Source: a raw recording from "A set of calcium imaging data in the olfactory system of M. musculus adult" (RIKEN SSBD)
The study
In vivo two-photon GCaMP imaging of the adult mouse olfactory system, from sensory neurons to mitral/tufted (M/T) cells, comparing activity during different kinds of nasal airflow and during odors at several dilutions.

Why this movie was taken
It is one recording of that collection, not chosen for what it shows, and may be uneventful. It films M/T cells in the olfactory bulb (dendrites in glomeruli, inferred) with amyl acetate 1:100000 and continuous nasal airflow instead of sniff pulses (odor, dilution and airflow inferred from file labels; the odor itself may be pulsed). A companion recording used periodic airflow. GCaMP variant not recorded. Both panels show the same 509 x 24 µm strip, 0.66 µm per pixel. Top: fluorescence (gray, lightly smoothed). Bottom: dF/F against the mean of 41-46 s, 4 µm blur: black no change, red +30%, yellow +80%, white +150% or more, blue -25%, cyan -50%. 188 frames, 0.106 s apart, each the mean of 3 scans, cover 41.0-60.8 s of a 315 s recording. Stimulus times are not recorded; onset of the first of six presentations, about 48 s, is inferred from other trials' signal timing. No motion or bleaching correction; detector offset not subtracted.

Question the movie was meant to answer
Does M/T cell fluorescence change around the inferred odor time under continuous airflow, and if so where, when and in which direction?

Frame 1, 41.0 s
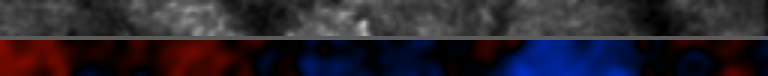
Mitral and tufted cells, the output neurons of the olfactory bulb, are active here before the inferred odor time. Each usually sends one apical dendrite into a single glomerulus, where axons of sensory neurons sharing one odorant receptor excite it and local interneurons inhibit it. GCaMP brightens when calcium enters during spiking and synaptic input, so it reports activity with a lag. The fluorescent patches, several tens of micrometers wide with dim gaps between them, are probably glomerular dendritic tufts bordered by unlabelled cell bodies.

In other work, sniffing paces this circuit, partly because many sensory neurons also respond to airflow pressure. Steady flow should weaken that pacing, so the experiment asks whether dilute amyl acetate still excites or suppresses particular glomeruli.

At this moment neighboring territories differ: the patch at one end of the strip and another nearby sit about 10% above their 41–46 s mean, while a broad patch farther along is 10–15% below its own. Changes matching patch-sized territories suggest ongoing activity shared by dendrites within a glomerulus, since M/T cells fire without odor. Because the reference includes this frame, "below" need not mean inhibited; that patch may simply be between active moments. Slight tissue movement could also contribute.

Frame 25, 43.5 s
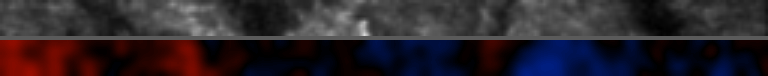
The M/T dendrites are spontaneously active in glomerulus-sized units, each on its own schedule, still before the inferred odor time. The broad patch, 10–15% low at the start, rises to about 16% above its mean by 41.2 s, dips again, and repeats at 41.8 s (about 18%) and 43.0 s (about 14%), each time filling its territory up to sharp borders; it is slightly low now. This supports the earlier caution: its low starting level was a trough between bursts, not sustained inhibition.

Other territories take separate turns. The second patch rises nearly 20% at 41.5 s, the larger central patch about 15% at 42.0 s, the end patch nearly 25% at 42.4 s, and a smaller central patch about 10% at 42.7 s. The end patch is mildly raised again now. Sister M/T cells may burst together through dendritic glutamate, gap junctions or shared sensory input, although in rats blocking the olfactory nerve did not significantly change spontaneous bulb firing (PMC3166066). Local inhibition may help to end each burst. Landmarks stay in place, so lateral movement is unlikely to explain this; slight focus shifts remain possible. An odor response must stand out from these swings.

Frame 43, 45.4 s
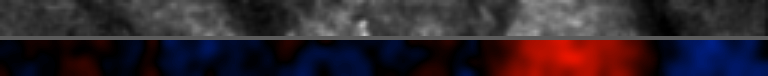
The M/T dendrites keep firing in brief, glomerulus-sized bursts before the inferred odor time, and the bursts move between territories. The end patch dropped to about 15% below its mean by 44.2 s, jumped to nearly 25% above it across the tuft by 44.8 s, and was back by 45.4 s. The broad patch sank to 13% below its mean at 43.8 s, gave a short burst to about 16% above it at 44.3 s, dipped again, then rose to just over 20% above its mean at 45.4 s, its strongest burst so far.

The second patch, raised together with the end patch at 43.5 s, was about 10% below its mean as the end patch's burst began. These two are therefore probably separate glomeruli that sometimes coincide. The patch beyond the broad one is now about 10% low; lateral inhibition could do this, but one coincidence cannot separate it from independent timing. Opposite changes in neighbors argue against a uniform focus shift. The rapid falls suggest short spike bursts followed by calcium clearance, and a single burst of this size would not establish an odor response.

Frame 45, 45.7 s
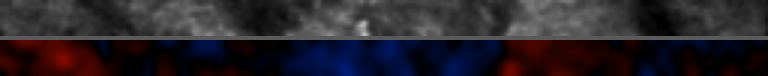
The broad glomerular territory is ending its burst: its M/T dendrites fall from just over 20% above their mean to about 4% in 0.2 s, dimming across the whole territory. Firing probably stopped or slowed sharply, letting calcium pumps and exchangers clear the dendrites. Because GCaMP lags calcium, the drop in spiking probably came first.

The end patch, slightly below its mean at 45.6 s, is now nearly 10% above it, a little more in parts of its territory. This could start another burst, less than a second after the last, but only one frame supports it so far.

The patch beyond the broad one climbs back from nearly 10% low to its mean as its neighbor quiets, as release from lateral inhibition would predict. However, the central dendrites remain about 5% below their mean at the same time, so release from the broad territory does not reach every neighbor. Independent timing remains plausible. All of this still precedes the inferred odor time.

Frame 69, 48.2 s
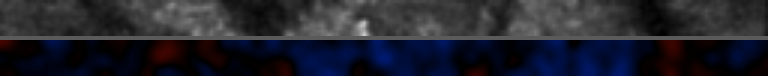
The M/T dendrites keep bursting territory by territory up to the inferred odor onset, with no odor response evident yet. The end patch's rise at 45.7 s proved brief; it fell to about 15% below its mean by 46.6 s, then jumped to about 20% above it at 47.0 s and 14% at 48.0 s. The broad territory drops to about 16% low at 45.9 s, as low as its burst was high, and bursts again to about 16% above its mean at 46.8 s. The patch beyond rises nearly 10% just after. Their near-joint rise weakens the idea that the broad territory consistently suppresses that neighbor; shared input or chance overlap could explain it.

By 47.3 s the broad territory is nearly 20% below its mean, while the second patch rises weakly, about 10%, with the end patch near its mean, supporting their separation. A fall that large in under half a second is fast for many GCaMP variants, so local focus shifts may add to calcium clearance.

At 48.2 s the central and broad territories are about 5% low, within their spontaneous range. Odor delivery, synaptic recruitment and GCaMP lag could still delay a response.

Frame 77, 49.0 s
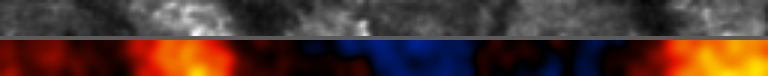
The M/T dendrites of two separate glomerular territories are strongly activated, in the first change that looks like an odor response. The second patch and the patch beyond the broad territory jump together, within one 0.1 s frame at 49.0 s, to about 45% and 60% above their means averaged over each tuft and 60–75% in their brightest parts. Earlier bursts reached about 25% on the same average. The second patch had risen to about 16% at 48.5 s and faded by 48.7 s, so that smaller burst was within its spontaneous range.

Amyl acetate probably activates sensory neurons feeding both glomeruli, whose glutamate drives their M/T cells nearly synchronously. The selectivity fits receptor tuning and argues against a focus shift: the broad territory between them stays near its mean and the end patch rises only about 12%. The larger central patch sits about 8% low, possibly through lateral inhibition, but it was already slightly low one frame earlier and has dipped similarly before. Only one frame shows the large rise, so persistence or repetition must separate odor drive from an unusually large coincident burst.

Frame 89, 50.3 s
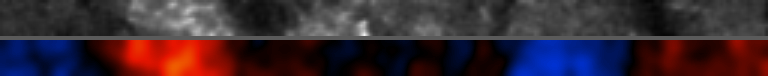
The M/T dendrites of the second patch and the patch beyond the broad territory sustain a strong joint activation for just over a second, then quiet. This is much better evidence of odor drive than the single frame at 49.0 s. By 49.3 s the second patch averages about 135% above its mean, with a core at 150% or more, and the other patch about 125%. Both ease at 49.6 s to about 80% and 55%, rise again at 49.9 s to about 140% and 105%, then fall by 50.3 s to about 30% and 10%, the second patch lagging.

Odor-driven glutamate release probably came in two waves about 0.6 s apart. Residual breathing, uneven odor delivery or a network rhythm could pace them. The broad territory rises about 10% with each wave, which leaves room for slight focus movement or weak shared drive. The end patch instead rises to about 20% in the trough between the waves, so the whole field is not moving together.

The decline could reflect odor ending, adaptation or feedback inhibition. The central dendrites return near their mean, while the broad territory sinks about 14% below its own and the end patch nearly 10%. Delayed inhibition could explain this, but both dips match their spontaneous troughs.

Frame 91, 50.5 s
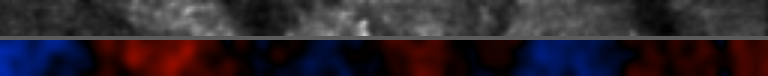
The M/T dendrites of the second patch are finishing their second wave of activation. They fall from about 30% above their mean to nearly 20% at 50.4 s and 11% now, and the whole tuft dims together. No renewed drive is visible, so spiking has probably slowed sharply and calcium is being pumped out. The partner beyond the broad territory was already near 10% and eases to about 5%, so the two glomeruli have nearly converged. The second patch's later return may simply reflect its larger peak rather than a longer odor input.

The broad territory eases from about 14% below its mean to 7% below, while the end patch stays about 10% low. If delayed lateral inhibition contributes, it may be starting to relax in the broad territory, but spontaneous troughs look the same. The larger central patch rises slightly, by less than 5% on average, within its spontaneous range. The fall could still be a pause between waves rather than the end of the response.

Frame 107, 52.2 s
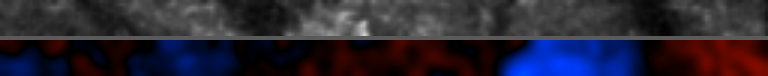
The two odor-responsive glomeruli drop back into their spontaneous range, and independent bursting resumes around them. The second patch lingers near 15% above its mean at 50.6–50.9 s and its partner climbs back to about 18% at 51.0 s, so the fall at 50.5 s was partly a pause. Residual odor drive could explain this weak wave, but the broad territory bursts to about 18% at 50.7 s, between them and as strongly as before the odor, so shared input, chance overlap or slight focus movement remain possible.

At 51.6–51.8 s the second patch and the end patch rise together to nearly 20%, the end patch outlasting it, while the former partner stays under 10%. The second patch then slips about 6% below its mean by 52.2 s, so the odor-time pairing has loosened.

The broad territory falls to about 15% low at 51.5 s, recovers to near its mean, then reaches about 17% low at 52.2 s. These troughs are no deeper than the one at 47.2 s, before any odor-like response, and follow a fresh burst, so odor-evoked suppression is not established; local inhibition or reduced input could produce them at any time.

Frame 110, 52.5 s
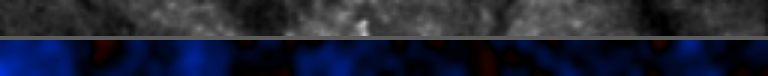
The M/T dendrites of the broad territory abruptly become active again after their deepest trough so far. They sink further to just over 20% below their mean at 52.3 s and are still 19% low at 52.4 s. By 52.5 s they are within about 3% of it across the whole tuft. A rise this fast requires new calcium entry, so its sister cells probably resumed spiking together. Slow inhibition wearing off alone should give a more gradual recovery; fresh excitatory input or sudden disinhibition fits better.

The patch beyond falls from about 12% above its mean to about its mean by 52.4 s, just before the broad territory recovers. Lateral release could explain that order, but their near-joint burst at 46.8–46.9 s argues against a fixed antagonism. The end patch sinks about 10% low, and the second and smaller central patches also dip, all within their spontaneous range. These opposite changes make a uniform focus shift unlikely, and no new odor-sized excitation appears.

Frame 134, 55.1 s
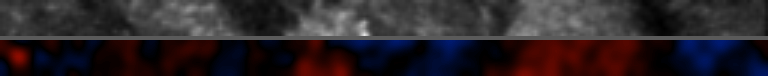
The M/T dendrites are back to bursting territory by territory, each within its pre-odor size range, and no second odor-sized response appears. The second patch fires two separate bursts about 0.6 s apart, each 20–25% above its mean, at 53.7 and 54.3 s, and falls back to its mean between them. The spacing resembles that of the two large waves at 49.3 and 49.9 s, so this glomerulus can repeat at that interval without strong drive, although two pairs could match by chance. Its former partner beyond the broad territory stays near or slightly below its own mean. Their separation supports the idea that a shared odor drive briefly synchronized them around 49–50 s.

The end patch deepens to about 16% below its mean at 53.2 s, partly recovers, then jumps from 8% low at 54.4 s to about 17% above at 54.7 s, probably through synchronous spiking of its sister cells. By 55.1 s most of it has cleared, leaving one small raised spot that may be a dendrite still active or slower to clear calcium.

The broad territory rises weakly several times, to about 10% at 52.8 s and 9% at 55.1 s, with dips of about 10% between, so any post-odor suppression there has lifted.

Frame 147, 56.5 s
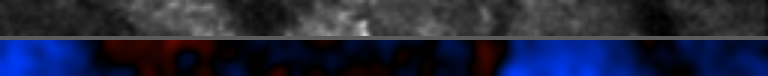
The M/T dendrites of the broad territory fire their strongest burst so far outside the odor-like response, then quiet without any odor-sized excitation nearby. The whole tuft reaches nearly 25% above its mean at 55.3 s, is back near it by 55.5 s and rebounds slightly at 55.6 s, then sits about 10–15% low from 55.8 to 56.1 s. It returns to its mean at 56.2–56.3 s and drops again to about 16% low by 56.5 s. Sister cells probably spike together, then pause through recurrent inhibition or loss of shared input while calcium clears. Such troughs without strong odor drive weaken the earlier idea that lateral inhibition after the odor caused the dip near 52 s.

The second patch dips about 10% during and just after this burst, and the patch beyond rises about 9% once the broad territory quiets. Lateral inhibition could contribute, but these changes are within spontaneous range. The end patch loses its last raised spot and stays about 15% low from 55.8 s, suggesting a pause or drop in firing.

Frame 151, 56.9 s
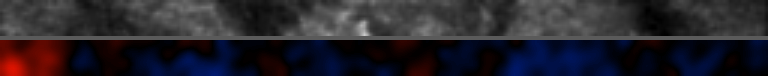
The M/T dendrites of the end patch break their silence and become active again, so the low firing noted at 56.5 s was a pause of about a second rather than a lasting drop. The tuft eases from about 17% below its mean to 8% below at 56.6 s, then crosses to about 10% above it at 56.7 s and stays there, reaching about 25% in its brightest part at 56.9 s. This rise needs new calcium entry, probably from sister cells resuming spiking together. It is weaker than the tuft's earlier bursts and held rather than brief, so firing may have resumed at a steadier rate.

The larger central patch rises about 8% at 56.7 s and has cleared by 56.9 s. It starts before the end patch crosses its mean, so shared drive is possible but unproven.

The broad territory recovers differently, climbing from about 17% to 5% below its mean without a burst, as tonic firing returning or inhibition fading would predict. The second patch slips slightly low, and neither former odor-responsive glomerulus shows renewed strong drive.

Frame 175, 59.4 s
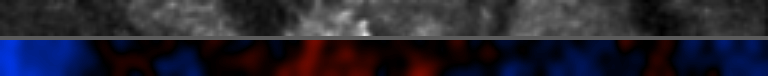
The M/T dendrites of the end patch and the broad territory, far apart in the strip, burst together and then fall low at different speeds, still without odor-sized excitation. The end patch's previous activity persists, 5–10% above its mean, until about 57.4 s and sinks to about 14% low by 58.4 s; the broad territory reaches 17% low at 58.1 s. At 58.6 s the end tuft is about 20% and the broad tuft about 13% above its mean, and the second patch rises weakly. The central dendrites and the patch beyond barely join in, so shared input to some glomeruli, or chance overlap, fits better than a uniform focus shift.

The two then part. At 58.9 s the broad territory is already about 17% low while the end patch fires a second, smaller burst of about 13%. The broad tuft is almost back at its mean by 59.4 s, when the end patch reaches a similar low. Burst-triggered inhibition from local interneurons could silence each tuft in turn. The broad tuft's drop is steep for GCaMP, so local tissue movement may add to it.

The smaller central patch moves from about 9% low at 57.7 s to about 8% high at 58.8–59.4 s, keeping its own schedule.

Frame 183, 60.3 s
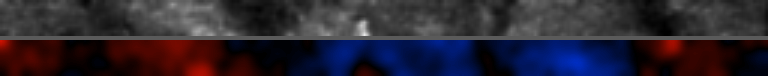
The M/T dendrites of the two former odor-responsive glomeruli become active together again, but only at spontaneous strength. The patch beyond the broad territory climbs from slightly below its mean to about 10% above it at 60.0 s and then eases. The second patch is still 8% low at 59.9 s, reaches about 16% above its mean at 60.2 s and begins to fade. This staggered, weak overlap contrasts with their jump within one frame to 45–60% at 49.0 s, so shared odor drive is not needed to explain it.

The end patch's cells resume firing abruptly: the tuft stays about 15% low through 59.6 s, reaches its mean one frame later and about 8% above at 59.8 s, sags, then rises again.

The larger central patch rises about 9% at 59.6 s and falls to 8% low by 60.2 s. After a weak rise at 59.7 s, the broad territory sinks about 11% low. Lateral inhibition could contribute, but the broad territory falls before the second patch bursts, and independent timing fits equally well.

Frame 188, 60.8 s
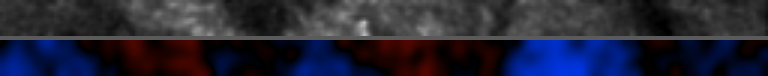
The end patch's M/T dendrites fire their strongest burst of the movie without the second patch or its former partner joining in. The tuft leaps from about 6% above its mean to 40% at 60.4 s, and higher still in its brightest part, decays through 27% at 60.5 s, and is about 9% low by 60.8 s. Sister cells probably spiked in one synchronous volley, then paused while calcium cleared.

This raises the roughly 25% ceiling I gave for spontaneous bursts: a tuft near 40% alone cannot identify odor drive, though a late odor effect here cannot be excluded. The activation at 49–50 s still stands out because two glomeruli rose together, exceeded 100%, and stayed high for about a second. It remains the best candidate odor response under continuous airflow, pending later presentations.

The broad territory deepens to about 20% low at 60.7 s, but was already about 10% low before this burst, so lateral inhibition from the distant end patch is not needed. The larger central patch recovers to slightly above its mean.

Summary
Mitral and tufted cells relay olfactory bulb output; their dendrites gather in glomeruli, where receptor-specific sensory axons excite them and interneurons inhibit them. GCaMP reports the resulting calcium with a lag. The fluorescent patches are probably single glomerular tufts, though some may hold more than one.

From 41 to 48 s, each tuft burst on its own schedule, typically 10-25% above its mean, with troughs of 10-20%, often within about half a second of a burst. At 49.0 s the second patch and the patch beyond the broad territory rose together. By 49.3 s they averaged about 135% and 125% above their means; they peaked again at 49.9 s and largely subsided by 50.5 s, with weak, staggered activity to 51.0 s. Shared sensory drive is the likeliest cause.

The broad territory between them was never strongly excited and was just over 20% low at 52.3 s. Independent bursting then continued, including the end patch's 40% burst at 60.4 s.

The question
Partly. M/T fluorescence rises strongly about 1 s after the inferred onset in two separate glomerular territories, the second patch and the patch beyond the broad one (49.0, 49.3 and 49.9 s), and is nearly over by 50.5 s. Its size, duration and synchrony exceed all other activity here, so dilute amyl acetate probably excites these glomeruli under continuous airflow. The companion recording with periodic airflow, over what looks like the same field, supports this: the same two territories rise at the same time, with two peaks. There the broad territory also responds, by 50-60% in each wave, but it stays within about 12% here, so airflow pattern may change which glomeruli the odor recruits. Suppression is not established: the broad territory's trough at 52.3 s resembles those at 47.2, before the response, and at 60.7 s. Each recording here covers one presentation, without recorded stimulus times or a blank trial, and the onset estimate itself came from signal timing. Repetition across the remaining presentations is needed.

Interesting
1. Whole tufts burst and quiet as units without odor-sized drive (broad territory at 41.8, 45.4 and 55.3 s), and different tufts are nearly uncorrelated. In the periodic companion, most tufts instead fluctuate with a period of about 0.6 s. Airflow therefore probably synchronizes territories when it is rhythmic. What drives the independent bursts under steady flow is open: in rats, blocking the olfactory nerve did not significantly change spontaneous bulb firing (PMC3166066), so dendritic glutamate or gap junctions may matter as much as sensory input. Confidence is high for the pattern, low for the mechanism, and some steep falls may include focus movement. Test with a calcium-insensitive reference label, then block glutamate receptors or remove connexin 36.

2. The two responsive glomeruli peaked twice, about 0.6 s apart, close to the companion's artificial sniff interval, yet the other tufts show no clear 0.6 s rhythm here. Uneven odor delivery, residual breathing or a network rhythm could pace the waves; the second patch also fired two small bursts 0.6 s apart at 53.7 and 54.3 s. Confidence is moderate that the waves are neural, low about the cause. Record respiration and odor concentration, and check whether the interval repeats.

3. The broad territory fell to its lowest level after the strong excitation faded, then recovered within about 0.1 s at 52.5 s. This could be delayed lateral inhibition ending in fresh activity, or an ordinary spontaneous trough, since it had burst normally at 50.7 s and reached nearly the same low at 60.7 s. Confidence in evoked inhibition is low. Compare trough depth and timing across odor and blank trials, then silence periglomerular or short-axon cells.

